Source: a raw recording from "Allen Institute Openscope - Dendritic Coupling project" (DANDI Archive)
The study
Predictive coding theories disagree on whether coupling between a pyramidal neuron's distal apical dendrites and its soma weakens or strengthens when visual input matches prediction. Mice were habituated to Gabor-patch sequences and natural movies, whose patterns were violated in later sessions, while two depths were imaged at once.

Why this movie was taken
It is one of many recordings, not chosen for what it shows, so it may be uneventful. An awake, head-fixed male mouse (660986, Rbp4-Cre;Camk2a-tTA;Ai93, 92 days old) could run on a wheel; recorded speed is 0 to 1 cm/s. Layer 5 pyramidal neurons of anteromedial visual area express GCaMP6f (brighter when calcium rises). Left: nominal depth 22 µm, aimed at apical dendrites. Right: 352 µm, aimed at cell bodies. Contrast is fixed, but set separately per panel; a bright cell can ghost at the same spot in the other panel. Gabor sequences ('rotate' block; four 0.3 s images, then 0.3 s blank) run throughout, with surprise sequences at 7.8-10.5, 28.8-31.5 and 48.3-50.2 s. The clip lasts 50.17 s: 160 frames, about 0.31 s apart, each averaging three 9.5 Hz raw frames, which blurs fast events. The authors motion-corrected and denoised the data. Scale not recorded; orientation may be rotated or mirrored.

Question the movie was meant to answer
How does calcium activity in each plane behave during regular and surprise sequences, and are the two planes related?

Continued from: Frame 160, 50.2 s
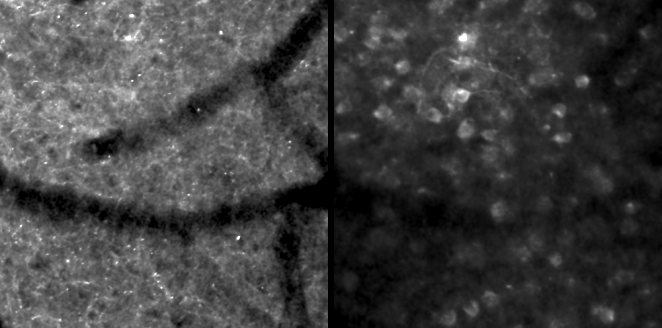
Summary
Layer 5 pyramidal neurons receive feedforward input largely on basal and perisomatic dendrites and feedback largely on apical tufts in layer 1; back-propagating and dendritic calcium spikes can link the compartments. Here GCaMP6f reports calcium at both depths, but few visible branches can be traced to a visible soma.

Activity stayed sparse throughout: single somata and small branch groups took turns while most cells barely changed. One group of spaced branches fired three times (0.9, 18.3, 21.8 s), each time with the same soma at the deep plane's corner. Many tuft branches lit up with a saturating soma at 13.6 s, and another soma rose together with several branches at 17.0-17.4 s; in both, the branches faded sooner than the soma. Further tuft events came at 20.5-20.8 s, and two somata and tuft branches brightened at 41.7-42.0 s. Other somata fired without a strong tuft event (26.5, 27.1-27.4, 36.0, 42.9 s). The surprises brought similar brief events, and the last ended with fine deep processes filling with calcium at 50.2 s.

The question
The movie answers this partly. In both planes, regular sequences brought sparse, shifting events, with no detectable locking to the 1.5 s repeat. Surprises brought events of the same kind (8.2-8.5, 10.1-10.7, 30.3-31.2, 50.2 s), and the active area was no larger than in regular sequences; the strongest joint events (13.6, 17.4 s) were regular. The planes are related in at least one probable cell: the corner soma and its branch group rose and fell together three times, all in regular sequences. An edge soma and one superficial spot also repeated (6.0, 15.1 s). Other pairings were seen once or failed to repeat, ghosts mimic some matches, and frame averaging hides spike order. Three surprises cannot exclude small effects, or show whether violation strengthens or weakens coupling.

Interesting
1. The corner soma and the branches between the vessels track each other (correlation up to 0.85, higher than with time-shifted traces), and the branch pattern at 18.3 and 21.8 s is almost wholly contained in that at 0.9 s. One coupled neuron is the simplest reading, consistent with tuft-wide, soma-coupled events in primary visual cortex (PMC6974354). Confidence is fairly high, but not certain; a z-stack tracing the trunk would settle it.

2. Somatic brightness poorly predicts visible tuft calcium. The shadowed soma was equally bright at 8.5 and 33.1 s, but branches lit up only the first time; at 42.9 s the upper soma surged without the curved branch of 41.7-42.0 s. Spike invasion may vary, since about 40% of somatic events fade before the tuft in primary visual cortex (PMC6974354), or the branches may belong to other cells. Imaging traced neurons during somatic recording would test this.

3. The broad tuft events at 13.6 and 20.8 s fall in the only two 2.5 s bins with recorded movement (1 cm/s). Active area in those bins was about four times larger in the superficial plane and twice in the deep plane, and two other clips of this mouse also show more activity while it moves. Arousal or movement may therefore drive more of this activity than the surprises do. With two bins this is only suggestive; pupil and wheel traces over whole sessions would test it.

